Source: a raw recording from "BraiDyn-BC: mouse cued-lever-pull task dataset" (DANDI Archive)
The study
25 water-restricted, head-fixed mice learned over 15 sessions to pull a lever with the right forelimb within 1 s of a tone and hold it for water, during wide-field cortical imaging. The collection also has rest and sensory-stimulation recordings.

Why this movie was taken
One routine excerpt, not chosen for its content. Awake male VG1-GC#117 (VGluT1-Cre::Ai162, 196 days old), training day 4; 32 of 47 trials rewarded that session. GCaMP6s in excitatory neurons reports population calcium, not single cells, through intact skull. Olfactory bulbs top, visual cortex bottom, left hemisphere left. Left panel: blue-excited fluorescence, fixed contrast. Right panel: blue minus violet dF/F against each pixel's 25th percentile in the clip, -5.0% (black) to +27.7% (white); brighter = more active; some blood-flow signal remains on vessels. Clip 0 to 59.4 s, 199 frames, about 0.3 s each (9 raw frames averaged), so faster events blur. No scale. Tones (0.2 s) at 3.9 and 41.4 s, both followed by successful pulls; water at 4.3 and 41.5 s. Many other pulls occur without a listed tone, the longest at 16.8-20.8 s; licks accompany most pulls. Load-sensor movement is highest in the first and last 2 s.

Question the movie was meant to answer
How does activity across the dorsal cortex relate to tone, pulling, licking and body movement early in training?

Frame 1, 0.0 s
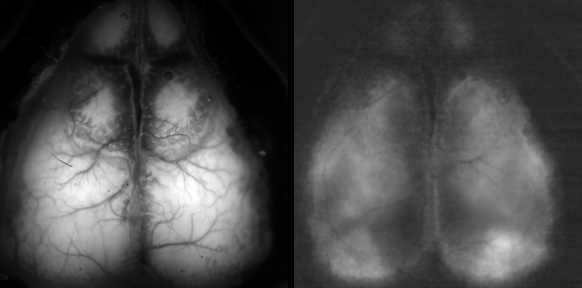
The dorsal cortex of this awake mouse is already active before the first tone, and the activity differs by region. Excitatory neurons carry GCaMP6s, which brightens as calcium enters during firing, so each patch pools many cell bodies and their processes, including axons arriving from elsewhere. Frontal motor areas lie behind the olfactory bulbs, somatosensory cortex behind and lateral to them, retrosplenial cortex along the posterior midline and visual cortex at the back. Thalamic input and connections within and across the hemispheres normally link these areas. The experiment asks how they are engaged by tone, right forelimb pull, licking and movement; the pulling limb is controlled mainly by left motor cortex.

At this moment visual cortex is the most active, with its strongest focus in the right hemisphere and a weaker one on the left. Frontal and somatosensory cortex are moderately raised on both sides, while retrosplenial and medial frontal cortex stay low. The mouse is just ending a brief lever pull, and the load sensor averages about twice its usual value over these 2 s. In other mice movement and arousal raise activity widely, so this is probably a movement-related state rather than a quiet baseline. The visual asymmetry has no known cause here; uneven visual input is one possibility. Dark branching lines over the right hemisphere are vessels with residual blood-flow signal.

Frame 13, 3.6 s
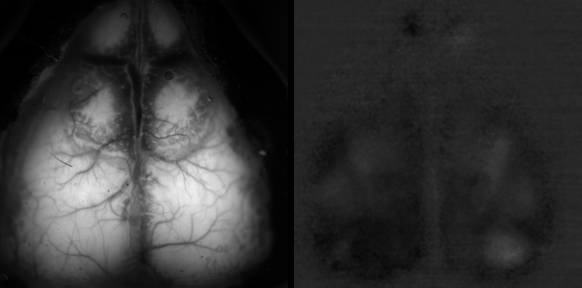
The cortex settles from a movement-related state into a quiet one just before the tone, and its regions switch off at different times. Visual cortex first climbs to a bilateral peak at about 0.6 s. Frontal motor cortex has already fallen by 1.2 s, about a second after the lever is released, whereas somatosensory cortex stays raised until about 1.8 s and fades by 3.0 s. Load-sensor movement averages 2.2 times its session mean in the first 2 s and 0.1 in the next 2 s, so motor drive, touch and body feedback, and arousal probably fell together. GCaMP6s decays slowly, so firing likely stopped earlier than the signal suggests.

Both olfactory bulbs brighten from 0.3 s, peak near 1.5-1.8 s, then fade. Their excitatory output neurons may have been driven by a bout of sniffing, although breathing was not shown and blood flow could contribute.

By 3.6 s only a right visual focus stands out. The visual asymmetry noted earlier is not fixed, since the left side matched or exceeded the right in between. The coming tone will therefore reach a largely quiet cortex.

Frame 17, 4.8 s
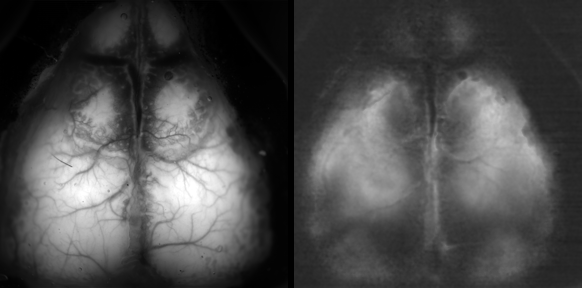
The cortex switches from quiet to broadly active within about a second of the tone, as the mouse licks (from 4.2 s), pulls and earns water (both 4.3 s). Frontal motor and somatosensory cortex are still near their low level at 3.9 s, when the tone sounds, rise faintly at 4.2 s, then climb steeply on both sides through 4.8 s. Medial frontal and retrosplenial cortex rise less, and visual cortex only modestly, so this differs from the visually dominated opening state.

The rise is bilateral although the right forelimb pulls, and lateral frontal cortex is even brighter on the right. Callosal links, licking, postural adjustment and arousal could all recruit both hemispheres. A medial somatosensory patch is slightly stronger on the left, which would fit right-limb feedback but is not proof. The rise begins with the licks and pull rather than at the tone, but slow GCaMP6s and frame averaging prevent separating tone, pull and reward.

The midline sinus and its tributaries brighten abruptly at 4.2 s and weaken by 4.8 s while cortex keeps rising, so they probably report blood flow or brain motion rather than firing.

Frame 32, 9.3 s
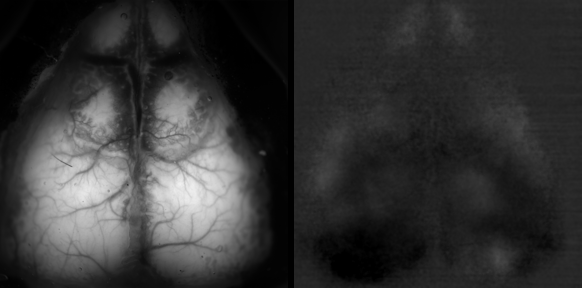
The broad activation outlasts the water and continues, at a lower level, for as long as the mouse holds the lever (to 7.8 s) and licks (to 7.6 s). Frontal and somatosensory cortex stay high to 5.4 s, when left visual cortex also rises slightly, then drop to about half by 6.3 s without reaching baseline. A weaker second wave follows within the same hold: frontal and lateral somatosensory cortex, probably including face and mouth areas, brighten on both sides at 7.2-7.5 s, and a medial somatosensory-parietal patch peaks around 7.8 s, at release. Continued licking and then a posture change could drive it. This patch is now stronger on the right, which weakens the earlier suggestion of right-limb feedback.

The olfactory bulbs brighten by 5.4 s, peak near 6.6 s and stay raised to about 9 s, so they are not simply following the first cortical wave. Sniffing while drinking is plausible.

By 9.3 s most cortex is quiet. Left visual cortex falls below its baseline while a small right focus persists; reduced firing or uncorrected blood-volume change could explain the dip.

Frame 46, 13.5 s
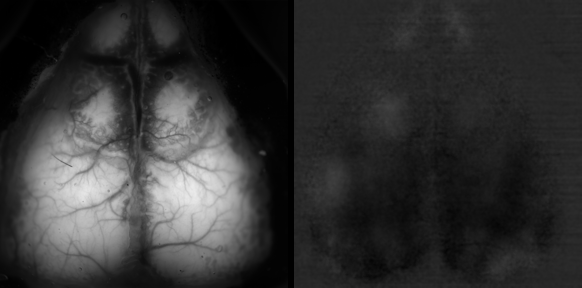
The cortex produces a second broad activation as the mouse pulls at 11.0-11.6 s and licks at 11.1-11.6 s without a listed tone or water, so neither is needed for this pattern. First, near 9.9 s, frontal and lateral somatosensory cortex lie below baseline, about 2 s after release. Baseline here is each site's 25th percentile, so this is a low point of the clip, not proof of active suppression.

At 11.1 s a left somatosensory site behind the frontal areas, where forelimb cortex is expected, is among the first to rise, fitting the right-limb pull, but by 11.4 s frontal and somatosensory cortex are strongly raised on both sides. They stay high at 12.0 s and are back down by 12.9 s, while visual cortex rises less and mainly in its right focus.

The midline sinus again peaks first and fades while cortex stays high, supporting a movement-linked blood-flow or motion signal. The olfactory bulbs repeat their lag, peaking near 12.3 s and still bright at 12.9 s, consistent with sniffing.

At 13.5 s weak left frontal and lateral somatosensory foci appear, opposite the pulling limb, but too faint to assign.

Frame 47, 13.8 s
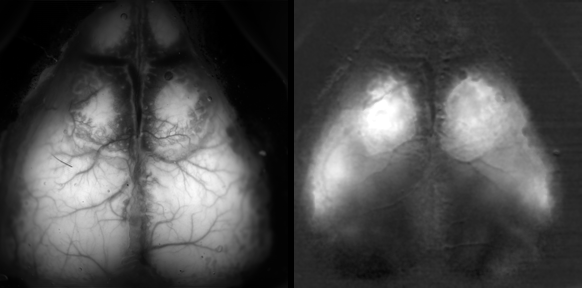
The cortex ignites a third broad activation, with a pull at 13.7-14.2 s and a lick at 13.9 s but no listed tone or water, within about one frame and concentrated in frontal motor and lateral somatosensory cortex. The weak left foci at 13.5 s, the frame just before or at pull onset, now look like the start of this wave, because the same two sites are the strongest on the left at 13.8 s, where frontal cortex reaches the display ceiling. The right hemisphere shows a similar but weaker pattern. The left lead fits the right forelimb pull, but 0.3 s averaging cannot order the hemispheres finely.

Medial parietal, retrosplenial and visual cortex remain low, and load-sensor movement is only 0.2 of average, so this is neither a uniform arousal-like rise nor vigorous body movement. The combined pull and lick is the likely driver: in a rest recording of this mouse, pulls with licks raise frontal cortex strongly and pulls without licks hardly do, which favours an orofacial contribution. The abrupt rear edges of the frontal patches follow vessels and may be partly optical. The olfactory bulbs are no longer raised, so sniffing-related activity does not lead this wave.

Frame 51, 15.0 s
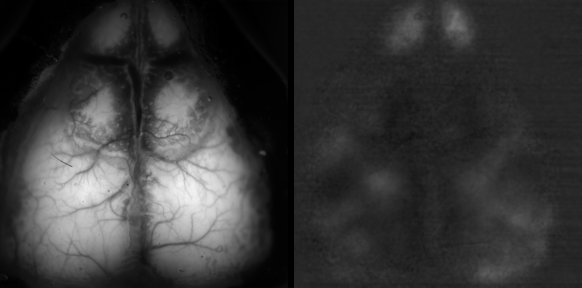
The third wave is over within about a second, and activity shifts from the front of the cortex to the back as it fades. Frontal motor and lateral somatosensory cortex fall steeply by 14.1 s, just as a medial somatosensory-parietal patch brightens; this patch peaks near 14.4 s, just after the lever is released at 14.2 s, is stronger on the left, and remains faintly visible at 15.0 s. The order fits brief motor output followed by limb or trunk feedback, with the left bias compatible with right-limb use. Since this patch favoured the right at 7.8 s, its side is not fixed.

The frontal fall is fast for GCaMP6s, so firing probably stopped abruptly, although imperfect blood-flow correction could steepen it. The right visual focus rises modestly from 14.1 to 14.7 s.

The olfactory bulbs begin rising by 14.4 s, peak near 14.7 s and stay bright at 15.0 s, when frontal cortex is quiet. Their repeated lag suggests that sniffing follows each bout, though breathing is not shown.

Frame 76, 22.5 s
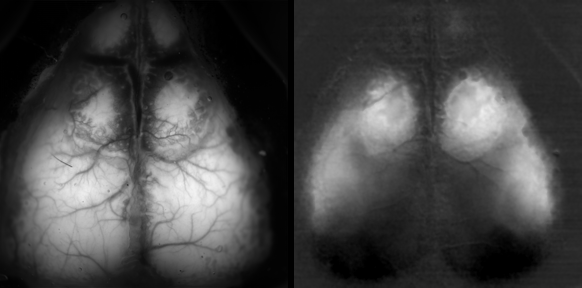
The cortex sinks into a deep low, is held active through the 16.8-20.8 s pull, then switches pattern as another pull begins. Near 15.9 s frontal and lateral areas are at the display floor, about 1.7 s after the last release, with midline cortex partly spared. By 17.4 s, with pulling and licking under way, frontal and somatosensory cortex are broadly raised, with the usual brief sinus brightening. The left medial somatosensory patch peaks near 18.0 s, far above its right partner, and stays the strongest site through 21.3 s, while frontal and lateral areas remain raised at a lower level and medial frontal cortex is low. Limb or trunk feedback is likely, but licks continue to 20.4 s, so pull and lick are not separated; slow GCaMP6s decay may prolong the patch past release.

By 22.5 s this patch has faded, and frontal motor and lateral somatosensory cortex are intensely active on both sides, as at 13.8 s. A new pull starts at 22.6 s and licks at 22.8 s, so pulling with licking probably drives this switch. Visual cortex falls below baseline bilaterally, through reduced firing or blood-volume change.

The olfactory bulbs rise slowly during the hold and peak near 21.6 s, 0.8 s after release.

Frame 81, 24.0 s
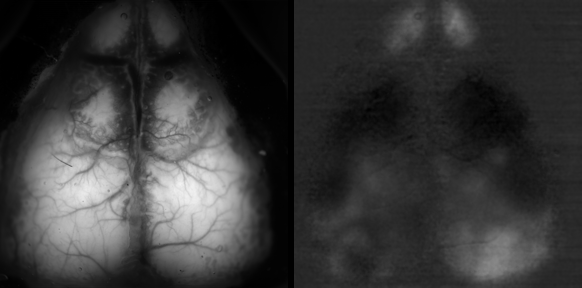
The cortex ends this frontal-orofacial bout, a 22.6-23.3 s pull with licks at 22.8-23.0 s, with the front-to-back sequence seen after the 13.8 s wave. Frontal motor and lateral somatosensory cortex peak at 22.8 s and drop sharply by 23.1 s, as licking stops. Medial somatosensory cortex then brightens on both sides, peaking near 23.4 s around lever release, with a broader, stronger patch on the left and a small discrete focus on the right. In mice hindlimb cortex lies behind and medial to forelimb cortex [PMC10097678]; the right focus is further forward and lateral than the patches, so it may be left-forelimb cortex and the patches hindlimb or trunk. The repetition supports motor output followed by body feedback, possibly as the mouse repositions its paws.

By 24.0 s frontal and lateral cortex fall below baseline. Firing may be suppressed after the bout, but blood volume typically rises a second or so after strong activity, so imperfect correction could also darken them.

Visual cortex recovers from its dip within about 0.6 s, fast for blood volume alone, and the right side then becomes the most active cortical area. The olfactory bulbs rise from 23.4 s as the frontal signal fades, again consistent with sniffing after this type of bout.

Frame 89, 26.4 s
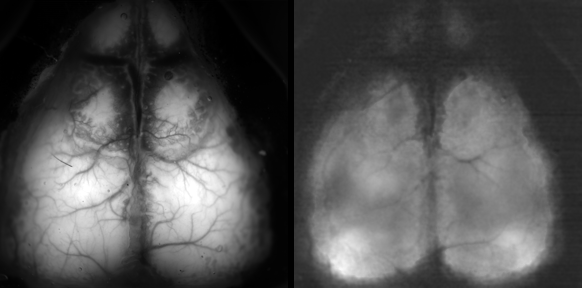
The cortex moves from a post-bout low to a local, right-biased pattern, then to a general activation reaching all visible regions. The frontal and lateral dip deepens to the display floor at 24.3-24.6 s; frontal cortex largely recovers by 24.9 s, lateral cortex about 0.3-0.6 s later. Reduced firing or delayed blood volume could contribute. The right visual focus and olfactory bulbs fade together.

By 25.2 s right medial frontal cortex, a strip of midline retrosplenial cortex and a discrete right lateral somatosensory focus brighten, and the lateral focus strengthens at 25.5 s while medial somatosensory cortex stays low. This is about half a second before the pull at 25.7 s, so movement preparation is possible. In mice, barrel and medial motor cortex are reciprocally connected, so left whisker movement or touch is an alternative; whiskers are not recorded.

With the pull (25.7-26.4 s) and licks (25.8-26.0 s), frontal and lateral cortex rise on both sides by 25.8 s, medial somatosensory cortex by 26.1 s, and by 26.4 s visual cortex is strongest, with a left medial somatosensory patch. This resembles the opening state, but load-sensor movement is only 0.2-0.5 of average, so vigorous body movement is unlikely to be the cause; visual input or arousal could be.

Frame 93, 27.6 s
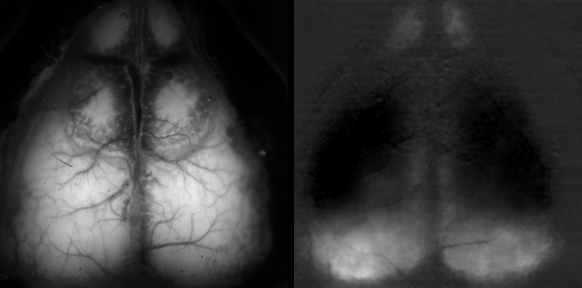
The general activation splits after lever release at 26.4 s: visual cortex stays active while frontal motor and lateral somatosensory cortex shut down below baseline on both sides. Visual cortex peaks at 26.7 s, strongest on the left, where it reaches the display ceiling, and retrosplenial cortex beside the midline joins it, just as frontal cortex begins to dim. By 27.3 s the frontal and lateral areas are below baseline, and they darken further by 27.6 s. The left medial somatosensory patch and the midline strips fade more slowly. Frontal cortex also fell first after the opening state, supporting their similarity, but this dip is deeper.

Visual cortex fades gradually and ends sharply against somatosensory cortex, so the difference probably follows area identity. Pulling and licking have ended while visual drive continues; neither gaze nor visual input is recorded, and low load-sensor movement argues against large body movements. The frontal fall, fast for GCaMP6s, suggests an abrupt firing pause, probably through inhibition or lost thalamic drive, although delayed blood-volume rise could deepen it.

The olfactory bulbs peak at 26.7 s, before the cortical fall is complete, then weaken, so sniffing may accompany this state.

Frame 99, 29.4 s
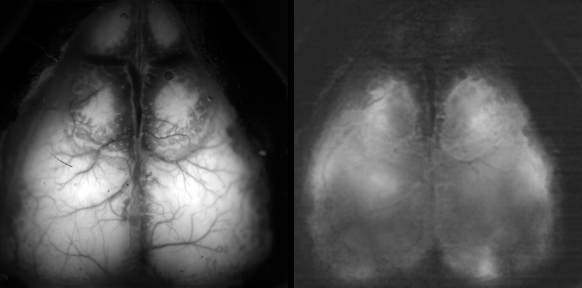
The cortex passes through a second or so of low activity, then ignites another broad activation with a pull at 28.8-29.2 s and licks at 28.9-29.2 s, but no listed tone or water. Visual cortex fades by 28.5 s, while frontal and lateral somatosensory cortex return to baseline over about 1.2 s, medial parts first. Blood volume may contribute to this slow recovery.

Right medial frontal and lateral somatosensory cortex rise faintly at 28.8 s, in the frame of pull onset, before both hemispheres surge at 29.1 s with the usual transient sinus brightening. The right lead weakens a left lead as a sign of right-limb pulling. By 29.4 s, however, the medial somatosensory patch is clearly stronger on the left, consistent with right-sided limb or trunk feedback.

The lateral part of right visual cortex dips below baseline at 28.5-28.8 s, and a separate focus just medial to it becomes the brightest visual site by 29.4 s, so neighbouring visual territories behave differently. The olfactory bulbs also dip, then return near baseline, without leading the wave.

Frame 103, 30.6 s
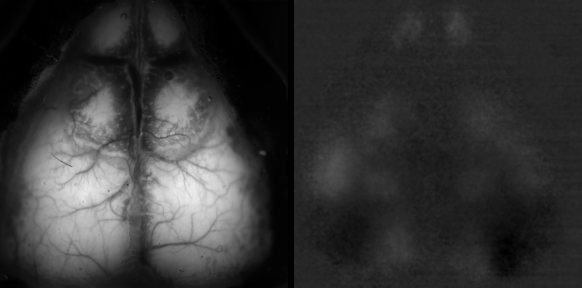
The cortex shuts down its broad activation within about a second and a half of lever release at 29.2 s, again from front to back. Frontal motor cortex dims from 29.7 s, while the left medial somatosensory patch holds and a matching patch emerges on the right. By 30.3 s the two are nearly equal, so the left bias at 29.4 s was brief. One-sided limb feedback followed by bilateral posture adjustment or paw replacement would fit, but paws are not tracked.

By 30.6 s most cortex is near baseline. The left lateral somatosensory focus outlasts its surroundings, so left face or mouth cortex may still be receiving input; recorded licks stopped at 29.2 s, so right whiskers are a possible source.

Lateral visual cortex drops below baseline on both sides, most deeply on the right, beside the focus that was bright at 29.7 s. Reduced firing or a delayed blood-volume rise could explain this.

The olfactory bulbs brighten at 29.7 s, peak near 30.0 s as frontal cortex falls, then fade, again consistent with sniffing late in a bout.

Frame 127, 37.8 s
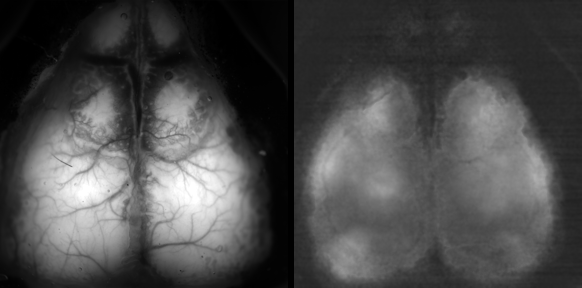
The cortex alternates between low states and three broad activations, one with each pull (32.1-32.5, 33.9-34.3 and 37.3-38.0 s), all with licks but no listed tone or water. At 31.8 s, about 0.3 s before the first pull, paired medial frontal foci are active while medial and most lateral somatosensory cortex lies below baseline. In other mice, medial secondary motor cortex is active before self-initiated movement, so preparation is possible; whisking is an alternative.

By 32.7-33.0 s all visible cortex is raised, with a clear left medial somatosensory patch, and frontal cortex falls by 33.6 s. With the second pull, medial frontal cortex reignites at 33.9 s and dominates at 34.2 s, and midline retrosplenial strips stand out. Frontal and lateral areas are below baseline at 35.4 s; by 36.6 s the dip has moved to medial somatosensory and right visual cortex. A small rise at 36.9 s fades before the third pull, when frontal and lateral somatosensory cortex reignite at 37.5-37.8 s, with the left medial patch and left visual cortex. The recurring left patch fits right-sided limb or trunk feedback.

The olfactory bulbs dip before the first and third activations and brighten only near 33.0 s, after release, so probable sniffing again comes late.

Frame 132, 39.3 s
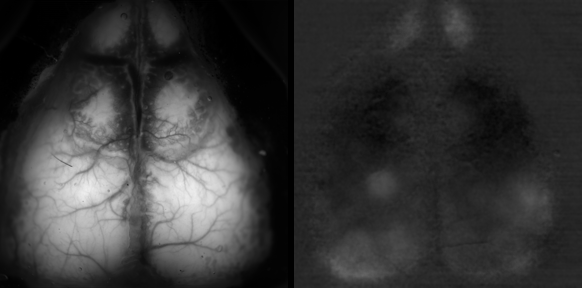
The cortex ends this broad activation front first, after lever release at 38.0 s, but three separate sites behind the motor areas outlast it. Frontal motor and most somatosensory cortex peak near 38.1 s, fall steeply between 38.4 and 39.0 s, and frontal cortex is below baseline on both sides by 39.3 s. As its surroundings fade, the left medial somatosensory patch is left as a small round focus more than a second after release, alongside right posterior-lateral somatosensory cortex, possibly whisker-related, and left visual cortex. GCaMP6s has already decayed in frontal cortex, so these sites probably still receive input, rather than simply retaining calcium signal. Limb or trunk feedback combined with left whisker input would fit, but neither is recorded, and the pull itself is over. No matching right medial focus emerges, unlike at 30.3 s, so bilateral posture adjustment is less likely here. The deep frontal dip may combine reduced firing with delayed blood-volume rise.

The olfactory bulbs rise from 38.1 s, peak near 38.7 s as frontal cortex falls, and then fade, again consistent with sniffing late in a bout.

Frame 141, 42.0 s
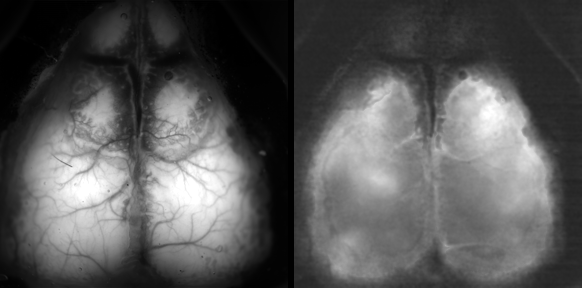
The cortex leaves its post-bout dip with medial frontal and whisker-related areas active, then erupts broadly around the second rewarded pull. By 40.2 s the frontal and lateral dip has lifted, while paired medial frontal foci and a right lateral somatosensory focus stand out, the pairing seen at 25.2 s. They fade by 41.1 s and return stronger at 41.4 s, while medial somatosensory cortex remains near or below baseline. Left whisker movement or preparation to pull could explain this.

The lever moves with the 41.4 s tone, and licks and water follow at 41.5 s, probably too soon for a tone-triggered pull, so the mouse had likely already decided to move. The 41.4 s frame may include tone and pull, but the similar pattern at 40.2 s precedes both.

By 42.0 s frontal cortex is strongest on the right, but the medial somatosensory patch is strongest on the left, reversing its dip. During a held pull this fits right-sided limb or trunk feedback, though the mouse is also licking, and bright vessels indicate some blood-flow or motion signal. The olfactory bulbs recover from a pre-tone dip without leading.

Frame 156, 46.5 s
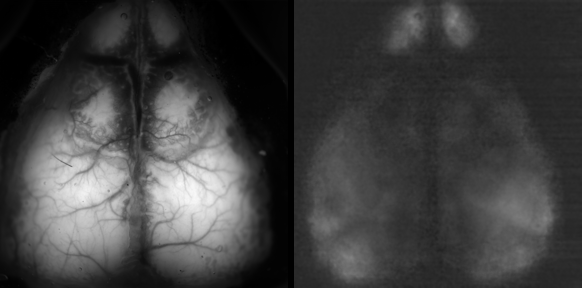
The cortex stays broadly active for as long as the mouse holds the lever (41.4-45.4 s) and licks (to 45.1 s), a slightly longer bout than after the first water, then narrows to posterior-lateral sites. Near 42.3-42.6 s the left medial somatosensory patch strengthens, while right activity spreads from frontal into somatosensory cortex, both reaching the display ceiling. Frontal cortex has dimmed by 43.5 s, but small somatosensory foci persist on both sides at 44.4 s. The right focus lies further forward and lateral than the left patch, in the fixed spot that brightened at 23.4 s, so the two probably represent different body parts, perhaps left forelimb and right hindlimb or trunk. Right-limb feedback alone, which I favoured at 42.0 s, therefore does not explain this phase.

From 45.0 s, around release, right posterior-lateral somatosensory cortex brightens anew, strongest at 45.6 s, and the olfactory bulbs, raised since 43 s, reach the highest level of the clip at 45.9 s. Rodents often couple whisking to sniffing, so left whisker input with sniffing is plausible, though neither is recorded. By 46.5 s frontal cortex is near baseline, while this site, left visual cortex and the bulbs stay active.

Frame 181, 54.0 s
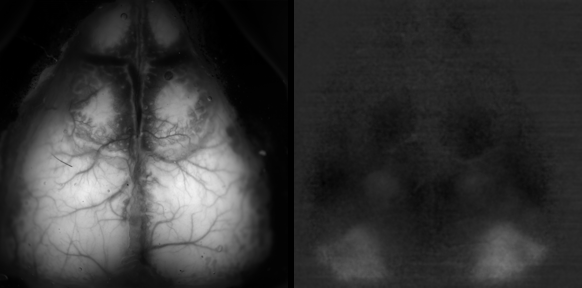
The cortex alternates twice between a general low and a broad activation with a pull and licks (47.9-48.6 and 51.8-52.4 s, no listed tone or water), each time ending with visual cortex active largely alone. By 47.7 s, about 2 s after the long hold ended, nearly all cortex is below baseline. Frontal and somatosensory cortex are broadly active from 48.3 to 48.9 s and again by 52.2-52.8 s. Paired medial somatosensory patches at 52.8 s, stronger on the left and just after release, fit limb or trunk feedback; at 48.6-48.9 s the left and right sides are about equal.

Visual cortex brightens strongly on the left by 50.4 s, beyond its 48.9 s level, so it probably receives new input rather than retaining calcium signal. Load-sensor movement is only 0.1 of average then, so body movement is an unlikely cause. By 54.0 s it is active on both sides, slightly more on the right. Gaze shifts are possible, but eyes are not recorded.

At 51.6 s midline cortex is spared while lateral areas dip deeply, so this low is regionally selective. The olfactory bulbs dip with both lows and peak about 0.5 s after each release, consistent with sniffing late in each bout.

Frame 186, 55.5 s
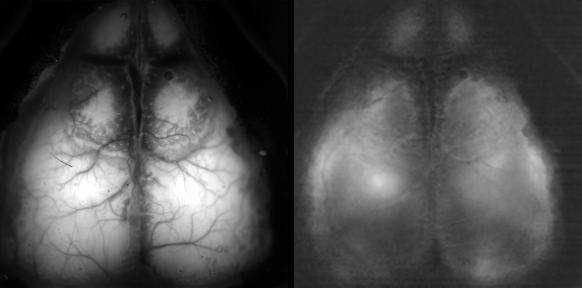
The cortex passes through a brief general low, then starts another broad activation with a pull at 54.8-55.3 s and licks at 54.8-55.1 s, this time centred from the outset on left medial somatosensory cortex; no tone or water is listed. Visual cortex loses its activity by 54.6 s and its lateral parts fall below baseline, so visual drive probably stopped abruptly; imperfect blood-flow correction could deepen the dip.

The left medial patch, faintly raised throughout this low, is already the clearest cortical focus at 54.9 s, at pull onset, and strengthens through 55.5 s, while its right counterpart stays diffuse. In the front-to-back bouts this region brightened as frontal cortex fell; here both rise together. Early right-sided limb or trunk feedback is likely. Lateral somatosensory cortex is strong on both sides by 55.5 s, compatible with licking.

Most visual cortex stays low apart from a small right focus. The sinus again brightens transiently at 54.9 s. The olfactory bulbs dip beforehand and become clearly bright only at 55.5 s, consistent with sniffing that follows rather than starts the activation.

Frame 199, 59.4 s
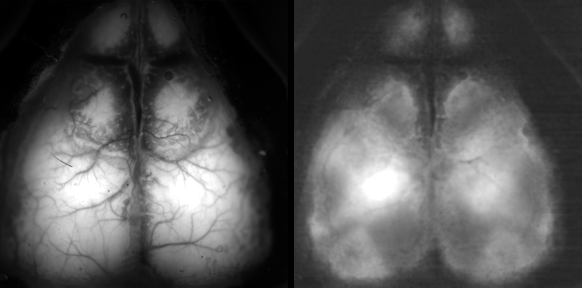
The cortex shuts down front first after the 55.3 s release, then enters a stronger activation in steps as the mouse pulls repeatedly (56.9-57.3, then briefly at 57.6, 58.4 and 59.1 s). Frontal motor cortex has dimmed by 56.1 s while the left medial somatosensory patch persists and the olfactory bulbs are bright. By 56.7 s most cortex is low, apart from small visual foci and faint somatosensory activity.

Broad activity returns by 57.6 s, eases at 58.2 s, then surges from 58.5 s in frontal and left lateral somatosensory cortex and by 58.8 s in both medial somatosensory areas. At 59.1-59.4 s frontal cortex is dimming as the left medial patch sits at the display ceiling, so its true peak is unknown. No licks are recorded after 57.0 s, but the load sensor averages 2.6 times its session mean in these last 2 s, so limb and trunk feedback from body movement probably drives both patches; right-limb use could add the left bias, but posture may contribute.

Visual cortex dominated the opening movement but is secondary here, so body movement does not have one fixed cortical pattern. The bulbs fall near baseline at 57.0 s, then stay raised, consistent with sniffing during the closing movement.

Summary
The dorsal cortex of this awake mouse switches between low states and broad activations lasting a second or a few, and nearly every activation goes with a lever pull and licks, whether or not a tone or water is listed. Excitatory neurons, linked through thalamic, intracortical and callosal connections, report their pooled firing as slow GCaMP6s calcium signals. Visual cortex dominates the opening (0-1 s), and most regions fall quiet before the first tone. Frontal motor and somatosensory cortex then rise on both sides with each of the 15 pulls of at least 0.4 s, and stay raised through the three long ones (4.3-7.8, 16.8-20.8, 41.4-45.4 s). Many bouts run front to back: frontal and lateral somatosensory cortex fall while medial somatosensory patches brighten or persist around or after release (14.4, 23.4, 39.3 s). Frontal and lateral cortex often then drop below baseline one to two seconds after release (15.9, 24.3, 27.6 s), and visual cortex sometimes stays active (27.6 s). The closing movement (57.6-59.4 s) engages nearly all regions, strongest in left medial somatosensory cortex.

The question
The movie answers this partly. Pulling with licking is the event best tied to activity, and it engages both hemispheres. The medial somatosensory patch peaks higher on the left in 13 of the 15 pulls, fitting right-sided feedback, but it lies behind the expected forelimb area, where hindlimb and trunk are represented, and it is strongest in the closing movement without recorded licks. In a rest recording of this mouse it is strong during vigorous movement and nearly silent while the lever is held almost still, so it is not a pure pull signal. Licking cannot be separated from pulling here, but in that rest recording pulls with licks raise frontal cortex to 14-20% and pulls without licks to under 4%, which favours licking as a driver of the frontal activity. Body movement is widespread in effect, but its pattern differs between 0.0 and 59.4 s, and visual-dominated states at 26.7 and 50.4 s come with low load-sensor movement. No tone response stands out: the 3.9 s frame shows no rise, the second pull starts with its tone, and the same activations occur without tones. One session cannot show learning.

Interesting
1. Frontal and lateral somatosensory cortex fall below baseline after several pulls while visual cortex stays active (27.6 s) or midline cortex is spared (51.6 s). Inhibition or lost thalamic drive could pause firing regionally. I am moderately sure of the pattern, less of its cause: baseline is only each site's 25th percentile, the deepest dips reach the display floor, and the delay also suits imperfectly corrected blood volume. Electrode recordings with independent haemodynamic measurement would test this.

2. The olfactory bulbs peak 0.3-0.8 s after lever release in 13 of the 14 pulls before the closing cluster (30.0, 38.7, 45.9 s), the exception being the first rewarded hold. Sniffing could be coupled to the end of a pull, or the bulbs could simply respond slowly. The timing is clear; sniffing is a guess. A nasal airflow sensor would test it.

3. Medial frontal cortex becomes active before a few pulls (25.2, 31.8 and 40.2 s, about 0.5, 0.3 and 1.2 s ahead), at 25.2 and 40.2 s with right lateral somatosensory cortex, while medial somatosensory cortex stays low. Movement preparation or left whisking could explain this. Confidence is low, since most pulls show no such lead; whisker video, whisker trimming and local silencing could separate these explanations.

